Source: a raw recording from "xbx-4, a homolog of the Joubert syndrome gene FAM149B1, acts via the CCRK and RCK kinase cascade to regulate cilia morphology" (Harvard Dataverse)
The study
XBX-4 is the worm homolog of the Joubert syndrome protein FAM149B1. The authors film GFP-tagged XBX-4 in sensory cilia of live wild-type worms and dyf-18 mutants (DYF-18 is the worm CCRK kinase), and deposit kymographs and particle velocities.

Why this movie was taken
It is one of many recordings (AWA, amphid and phasmid neurons) collected to look for particle movement. All were deposited, including those filed as not moving or discarded, so movement should not be assumed. This one shows the head of a dyf-18 mutant at the amphid sensory cilia. Grey is GFP::XBX-4, expressed from the xbx-4 promoter (promoter and tag order inferred from the file name); dendrites and tissue autofluorescence may also appear. Single plane, one channel (488 nm), 228 frames 0.301 s apart, 0 to 68.3 s, 0.133 µm per pixel (field about 68 µm). No stimulus is recorded; age, immobilisation and orientation are unknown. Gamma 0.5, bright spots may clip, no bleach correction. The stack was probably motion-aligned: shifting black edges and whole-image jumps or rotations can be artefacts.

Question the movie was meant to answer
In a dyf-18 mutant, where is GFP::XBX-4 in the amphid cilia, and do any particles move along them?

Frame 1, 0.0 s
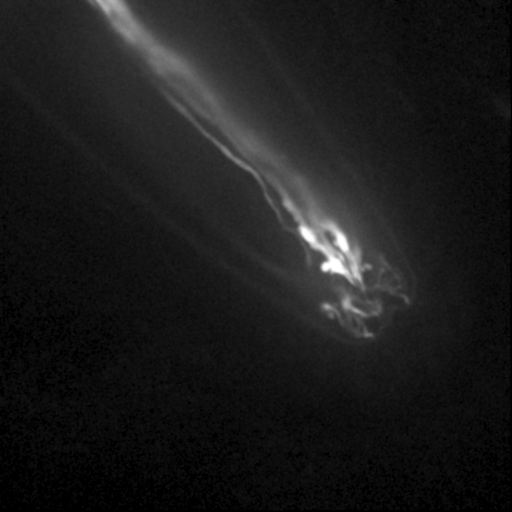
The amphid is a paired sense organ of the worm's head. Each of its neurons sends a dendrite to the nose and ends in a cilium, and the channel cilia lie bundled in a pore. Cilia make no protein, so in other work kinesin-2 motors carry intraflagellar transport (IFT) trains toward the tip and dynein returns them. DYF-18, the CCRK kinase, acts with the MAK-like kinase DYF-5 to restrain cilium length and keep motors and IFT cargo correctly distributed. This recording asks where GFP::XBX-4 sits without DYF-18, and whether any of it moves.

In this mutant, GFP::XBX-4 fills the dendrites smoothly but is far more concentrated at their ciliated endings. The dendrite bundle is dim and hazy, partly out of focus, with one thin process running separately beside it. Near the nose, several swollen, near-clipped pools a few micrometres long lead into tapering strands that converge toward the presumed pore. The pools are probably ciliary bases and proximal cilia holding excess protein, though swollen dendrite tips would look alike. Fainter curled, branching processes beyond could be non-channel or misshapen cilia, or other head neurons' endings. Without a wild type here, I cannot assign these shapes to the mutation, and one frame cannot reveal transport.

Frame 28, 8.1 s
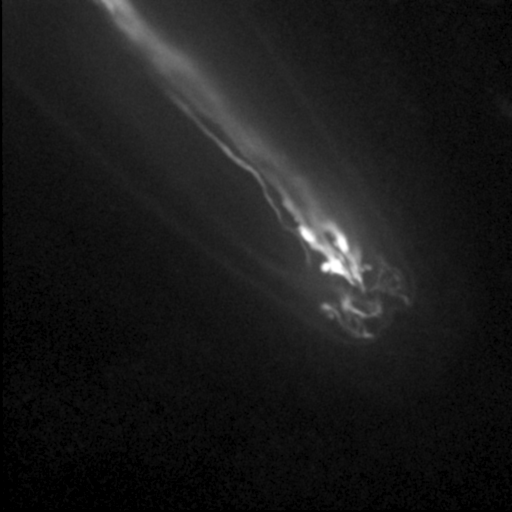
Over these eight seconds GFP::XBX-4 holds its distribution in the mutant endings. The swollen pools keep their outlines, the round lobe stays attached to the lowest pool, and the strands toward the pore neither lengthen nor gain a distinct spot. The pools are therefore stable reservoirs on this timescale, with protein either retained there or exchanging without net change; a still distribution cannot separate the two.

No particle can be followed along a cilium or the separate thin dendrite. In wild-type amphid cilia, IFT trains run at roughly 0.5 to 1.3 µm/s, so one could cross several micrometres in this interval. That does not exclude transport: faint trains could be hidden by the near-clipped pools.

The slight dimming is uneven. The uppermost pool and the round lobe lose about a tenth of their signal, while the link beyond the pore and one arm of the U-shaped nose process lose none. Bleaching alone should fade them all, so a small tilt or focus change probably contributes. It would also explain why the other fine processes at the nose blur although their main curves persist.

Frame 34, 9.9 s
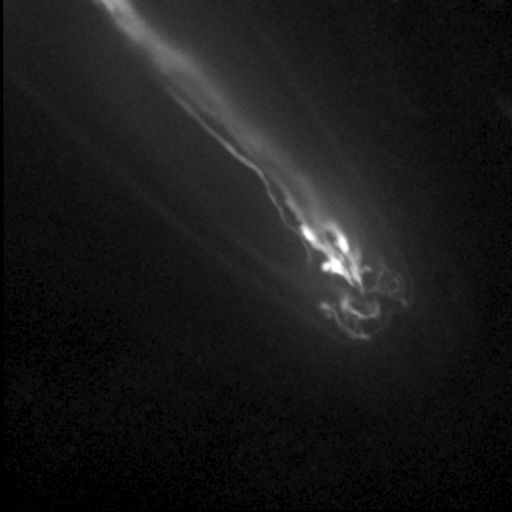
GFP::XBX-4 stays in place in the mutant endings, with no particle moving along the strands between the pools and the pore. Sampling was close enough here that a train at wild-type IFT speed would have advanced about 1 to 2 µm in small, followable steps, so bright, well-separated trains are now a less likely explanation. Faint or crowded trains could still be lost in the glare of the pools, and 1.8 s is too short to exclude rare ones.

What does change is the pose of the head. The dendrites swing sideways by about half a micrometre relative to the endings, the uppermost pool loses about a fifth of its signal within a second, and the hooked far-side nose process blurs while the link beyond the pore sharpens. Export would not move the dendrites or sharpen neighbours, so a small tilt, or rotation left by image alignment, explains this better than protein leaving the pool.

The separate thin dendrite bends toward the uppermost pool, and a faint thread continues beyond it. That thread may be the dendrite's own ending, but a single plane cannot show whether the two connect or merely overlap.

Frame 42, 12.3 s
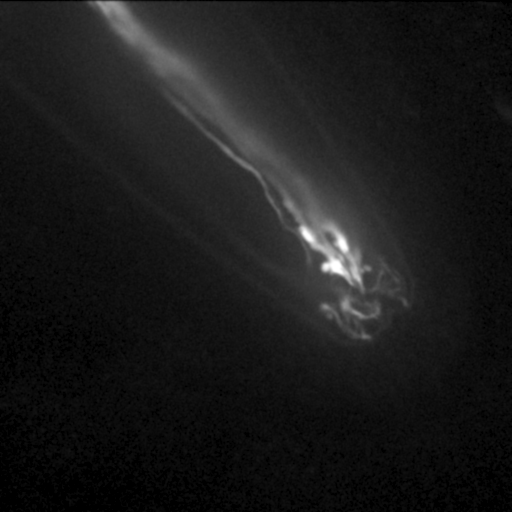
GFP::XBX-4 remains held in the same ciliary pools, and no spot travels toward or away from the pore over these 2.4 s. A train at wild-type IFT speed would have covered about 1 to 3 µm, so this adds to the evidence against bright, frequent trains outside the glare of the pools. Faint, rare or overlapping ones remain possible. The uneven thickening on the process leading into the uppermost pool also keeps its place, so it is more likely a fixed swelling or an overlap of processes than moving cargo.

The dendrites swing partway back toward their earlier position, by about 0.3 µm, while the endings barely move. As they do so the uppermost pool regains part of its lost signal and the hooked far-side nose process sharpens again. That the dimming reverses together with the dendrites' position points to a small head tilt, or residual rotation after image alignment, rather than dendrite bending, protein import or ciliary remodelling.

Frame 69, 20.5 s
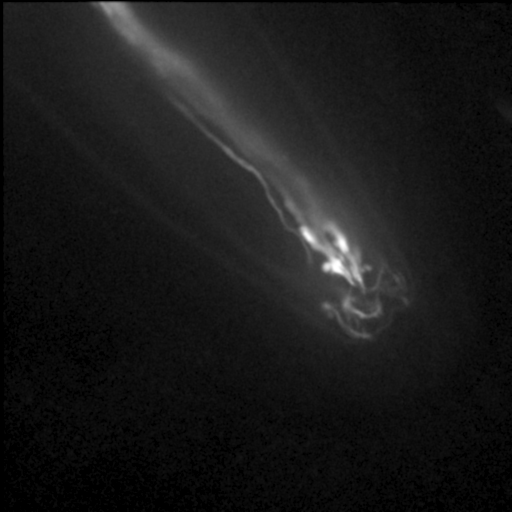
The mutant endings still keep GFP::XBX-4 in the same pools and strands, now unchanged in layout for about 20 s. The round lobe stays joined to the lowest pool, so it is neither shed nor carried away during this interval. The pools nevertheless fade more than the dendrites: the uppermost pool and the lobe lose roughly 15 to 25% of their signal, the dendrites about 5%, and much of the loss comes within about a second near 19 s. Steady bleaching would not act so abruptly or so unevenly, and no protein appears in the dendrites in exchange.

No spot progresses along the strands or the separate thin dendrite. This adds only modest evidence against transport, because faint trains would be lost in the glare of the pools.

Beyond the pore, one arm of the U-shaped process and the curved link beside it become clearer by about a third as the pools fade, while finer neighbouring processes blur. Such opposite changes suggest that these endings lie at different depths and that focus shifted between them, rather than that cilia grew, retracted or exchanged protein.

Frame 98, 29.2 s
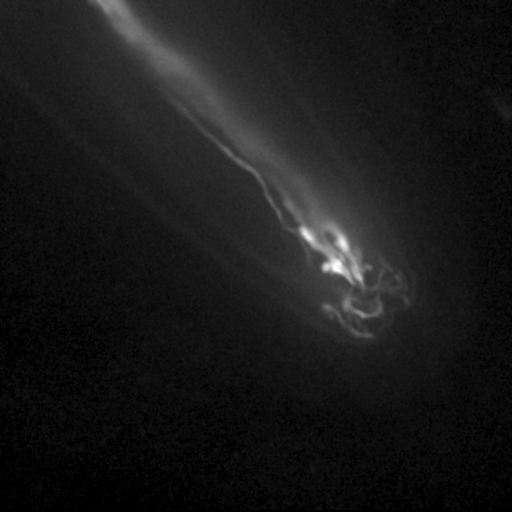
GFP::XBX-4 remains confined to the same mutant endings over these 8.7 s. The pools, the attached round lobe and the tapering strands keep their layout, and no spot advances along the strands, the separate dendrite or the curved processes beyond the pore. Rare or faint trains remain possible.

Between about 23 and 26 s the lobe dims and the hooked far-side process nearly fades out, and both then recover while the link beyond the pore does the opposite. Protein would hardly leave and return to separate endings in three seconds, so this brief episode is best read as another small focus or tilt change.

The pools have dimmed enough since the start that their brightest parts look less clipped, yet no discrete particles emerge there. This slightly favours a diffuse or densely packed reservoir over a few hidden bright trains, although blur could still merge small ones. One pool continues to curve around the same dark gap, which is probably a space between adjoining processes or a looped ending; a GFP-excluding compartment would look similar. Its persistence argues against rapid reshaping of this ending.

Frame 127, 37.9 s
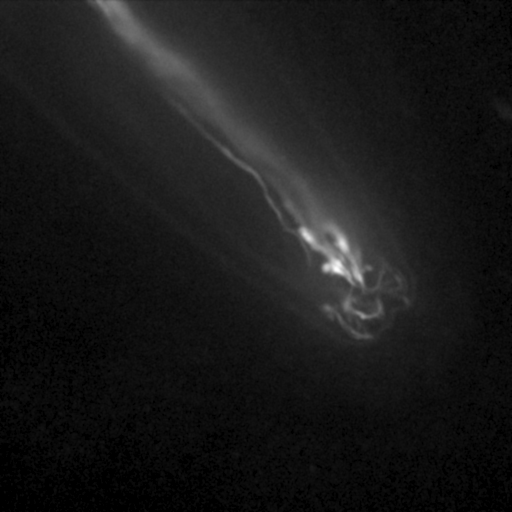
GFP::XBX-4 stays in the same mutant endings, now for about 38 s, and their layout does not visibly change. The pools, round lobe and converging strands keep their places, and no spot progresses along them, the separate thin dendrite or the curved processes. Even the dimmer nose processes, where pool glare matters less, show only fixed thickenings. This weakens the case for bright, frequent trains there, although faint or crowded ones would still escape notice.

The pools fade by about another tenth while the separate dendrite barely does, so their dimming still owes more to focus than to bleaching.

A faint curved link between the pore end of the strands and a branched process beyond persists at about the same strength. It neither lengthens nor brightens, so it is not a growing cilium. The link could mean that a cilium continues past the presumed pore, but a neighbouring ending crossing at another depth would look the same. A single plane cannot decide between them, so this is not evidence of an overlong cilium.

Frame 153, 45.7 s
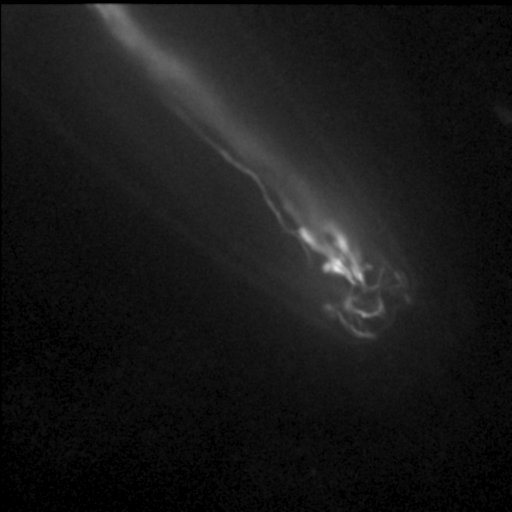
GFP::XBX-4 stays in the same pools, round lobe and strands in this mutant, with the layout unchanged for about 46 s. No spot advances along the strands, the curved nose processes or the separate dendrite, whose signal stays continuous. That favours XBX-4 spread through the dendrite's cytoplasm over bright, discrete carriers, though dim or rare ones could be missed.

The pools lose nearly a fifth of their signal in these 8 s, yet the dendrites do not dim and one arm of the U-shaped process grows clearer. Bleaching should fade all of them, and export should brighten a neighbouring strand or dendrite, which is not seen. The pools are therefore probably sliding out of focus. That does not show they are immobile: diffusion along a long dendrite would probably take minutes or more, and exchange between pool and cilium would stay hidden when both are illuminated.

The dendrites shift together by about 0.4 µm relative to the endings, which fits residual head motion or image alignment rather than growth or bending.

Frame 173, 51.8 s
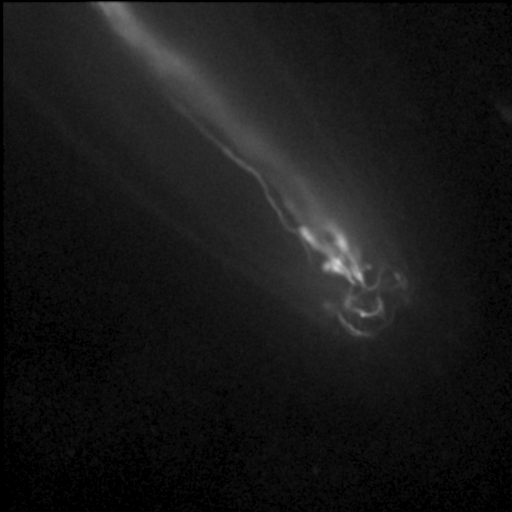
GFP::XBX-4 stays in the same pools, round lobe and strands of the mutant endings, and the separate dendrite remains smooth, with no spot progressing along it. Sampling about once a second, when a train at wild-type IFT speed would move roughly 0.5 to 1.6 µm, adds a little more evidence against bright, frequent trains but cannot exclude faint or rare ones.

The thickening at the bend of the U-shaped process stands out more sharply but keeps its place. It is therefore probably a fixed accumulation, or a stretch of process seen end-on, rather than travelling cargo.

The faint link from the pore end of the strands now runs as a smooth curve into one arm of the process I called branched, while its sideways connection fades. Two endings crossing at different depths would explain this, so the branching is less certain than I implied. Neighbouring endings blur as others sharpen, which favours a small tilt or focus change over ciliary remodelling.

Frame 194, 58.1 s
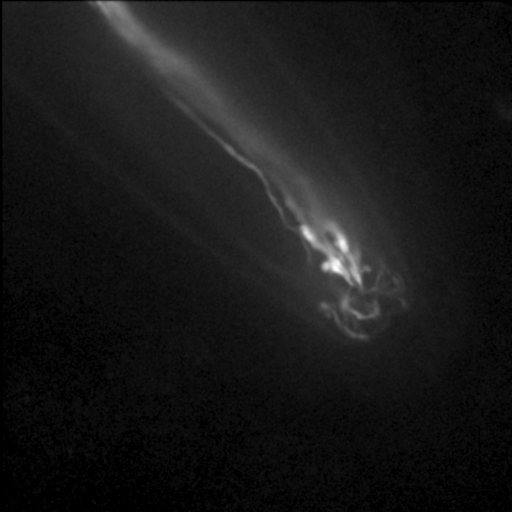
GFP::XBX-4 keeps the same layout in the mutant endings until about 57 s, by when the pools have faded to a third to a half of their starting signal. Within the next second the pools, round lobe and strands sharpen and brighten together, gaining about half as much again, while the curved process beyond the pore fades. The dendrites swing sideways by about 0.4 µm in the same moment. Protein could hardly refill several separate endings at once that fast, so a tilt or focus shift is far likelier than import. The recovery also shows that most of the earlier fading was reversible defocus rather than bleaching.

The bright thickening on the U-shaped process fades in place, without a spot leaving along either arm. Its prominence thus depended on focus, which fits a stretch seen end-on, though a small fixed accumulation remains possible.

A second dendrite now runs clearly into the uppermost pool, while the separate thin dendrite dims as it approaches. The pool probably belongs to that second dendrite, and the thin one may merely cross nearby. Still no particle progresses along the strands, even where they are sharper.

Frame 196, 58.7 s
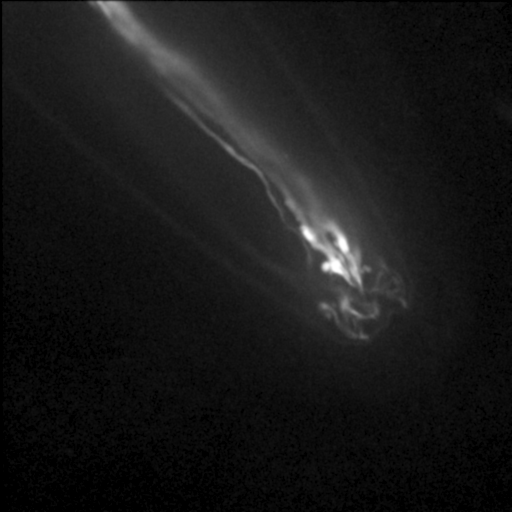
GFP::XBX-4 keeps the same layout in the mutant endings, while the focal shift seen a moment ago continues and is nearly complete by 58.4 s. The separate pools and the round lobe brighten together to near clipping, as the link beyond the pore and one arm of the U-shaped process fade and the opposite arm sharpens. A single process changing in opposite ways along its length must run through depth. Coordinated import into several endings is very unlikely this fast, and the dendrites show no advancing front of protein.

The dendrite feeding the uppermost pool sharpens further, and its small swelling stays in place, so this is probably a varicosity or an overlap rather than moving cargo. The last stretch of the separate thin dendrite dims as its neighbour sharpens. This supports the two lying at different depths and crossing, although a connection remains possible.

No spot advances along the strands or dendrites. A train at wild-type IFT speed would have moved only about 0.3 to 0.8 µm, so this short interval adds little evidence against transport.

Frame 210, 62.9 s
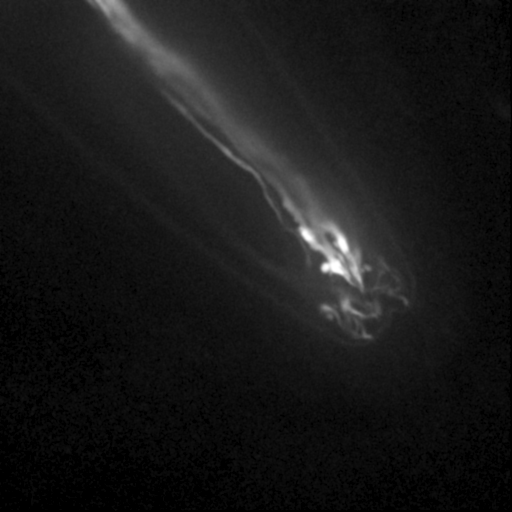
GFP::XBX-4 remains in the same pools and strands of the mutant endings, with no spot advancing toward or away from the pore over these 4 s. Here a train at wild-type IFT speed would move roughly 0.3 to 1.2 µm between the moments compared. This again disfavours bright, well-separated trains but leaves faint or crowded ones possible.

The round lobe becomes brighter and more distinct from the lowest pool, yet stays joined to it. Because the dendrite feeding the uppermost pool also sharpens and the far-side nose process regains its hooked end, focus or tilt is a likelier cause than protein loading. The lobe could be a swollen ending or a bulge of membrane; other ciliated worm neurons shed vesicles, but no release is visible here.

That dendrite now shows an uneven edge and several swellings rather than one. They keep their spacing as the dendrites shift slightly together, so they are probably fixed varicosities or overlapping neighbours, not a procession of cargo.

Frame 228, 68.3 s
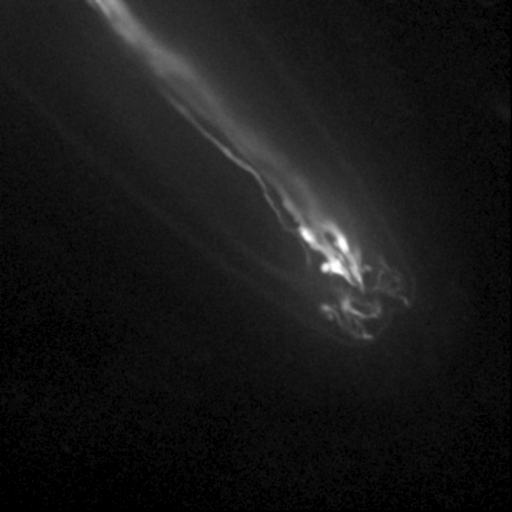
GFP::XBX-4 ends the recording in the same mutant endings: the pools, attached round lobe and converging strands keep their layout, and no spot advances along them, the curved nose processes or the dendrites. A train at wild-type IFT speed would move about 0.5 to 1.2 µm between the moments compared. Over 68 s, the simplest reading is a stable, mostly diffuse or densely packed pool without bright, frequent trains. Faint, rare or crowded trains, and diffusive exchange, remain possible, and without a wild type none of this can be pinned on loss of DYF-18.

The last stretch of the separate thin dendrite becomes clearer, curving faintly to the edge of the uppermost pool. This weakens my earlier preference for a simple crossing: it may join the pool, or pass beside it and continue as the faint thread beyond. Some far-side nose processes change sharpness while keeping their positions, again fitting focus or tilt rather than remodelling.

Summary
Amphid neurons make ciliary proteins in their cell bodies and supply them through dendrites to cilia at the nose. In other work, IFT motors carry cargo along those cilia, and DYF-18 acts through DYF-5 to restrain their length [PMC9391949]. In this dyf-18 mutant, GFP::XBX-4 fills the dendrites smoothly and concentrates in swollen endings, probably ciliary bases and proximal cilia, with tapering strands converging on the presumed pore. Fainter curled processes lie beyond.

This layout persists from 0 to 68.3 s. Until about 57 s the pools dim unevenly, with abrupt losses near 8 and 19 s, to a third to a half of their starting signal, while one arm of the U-shaped process and the link beyond the pore become clearer. Between about 57.8 and 58.4 s most of this reverses, and the pools end at roughly 80 to 90%. The dendrites swing sideways by about half a micrometre near 8 to 11, 45 to 51 and 58 s. Such reversible changes fit head tilt or focus, with modest bleaching, better than protein movement or remodelling. The pools therefore look like stable reservoirs, although balanced exchange would be invisible.

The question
The movie answers partly. GFP::XBX-4 lies mainly in the swollen endings and strands, with weaker signal in dendrites and curled nose processes; 0, 37.9 and 68.3 s show this best. Without a base or transition-zone marker, base, cilium and dendrite tip cannot be separated firmly.

No particle was resolved moving along any process. Followed frame by frame through the steady stretches, a spot moving at 0.7 µm/s and adding 10 to 20% to the local signal would have stood out on the strands, most nose processes and the thin dendrite. The pore strands flicker by a few percent, but no more directionally than places away from the cilia. In one wild-type recording of this dataset, one strand does show faint movement toward the tip at about 0.8 to 1 µm/s. Fainter, rare or crowded trains therefore remain possible here, since out-of-focus light covers the strands and focus changes interrupt them.

Two wild-type recordings also concentrate GFP::XBX-4 in the endings, so that alone is not a mutant effect. Their bundles look straighter, whereas curled or bent endings recur in three other dyf-18 recordings. This fits misshapen mutant cilia, but the animals are few and lie at different angles.

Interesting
1. A round lobe stays joined to the lowest pool throughout. It could be a membrane bulge, a vesicle that fails to detach, or another neuron's swollen ending. I am confident it persists, but not of its identity. A membrane marker, z-stacks and longer recordings, beside wild type, would test this.

2. One ending curves around a dark gap that survives the focus changes. It may be a space between processes, a looped ending or a compartment excluding GFP. I favour a space or loop, with low confidence. Electron microscopy, or a cytosolic marker with a transition-zone marker, would distinguish them.

3. A faint link runs from the pore end of the strands into a curved process beyond, clearest from about 20 to 57 s. It could be a cilium extending past the pore or a neighbour crossing at another depth. I cannot choose. Single-neuron labelling with z-stacks would trace it, and wild-type and dyf-18-rescued worms would show whether it depends on DYF-18.

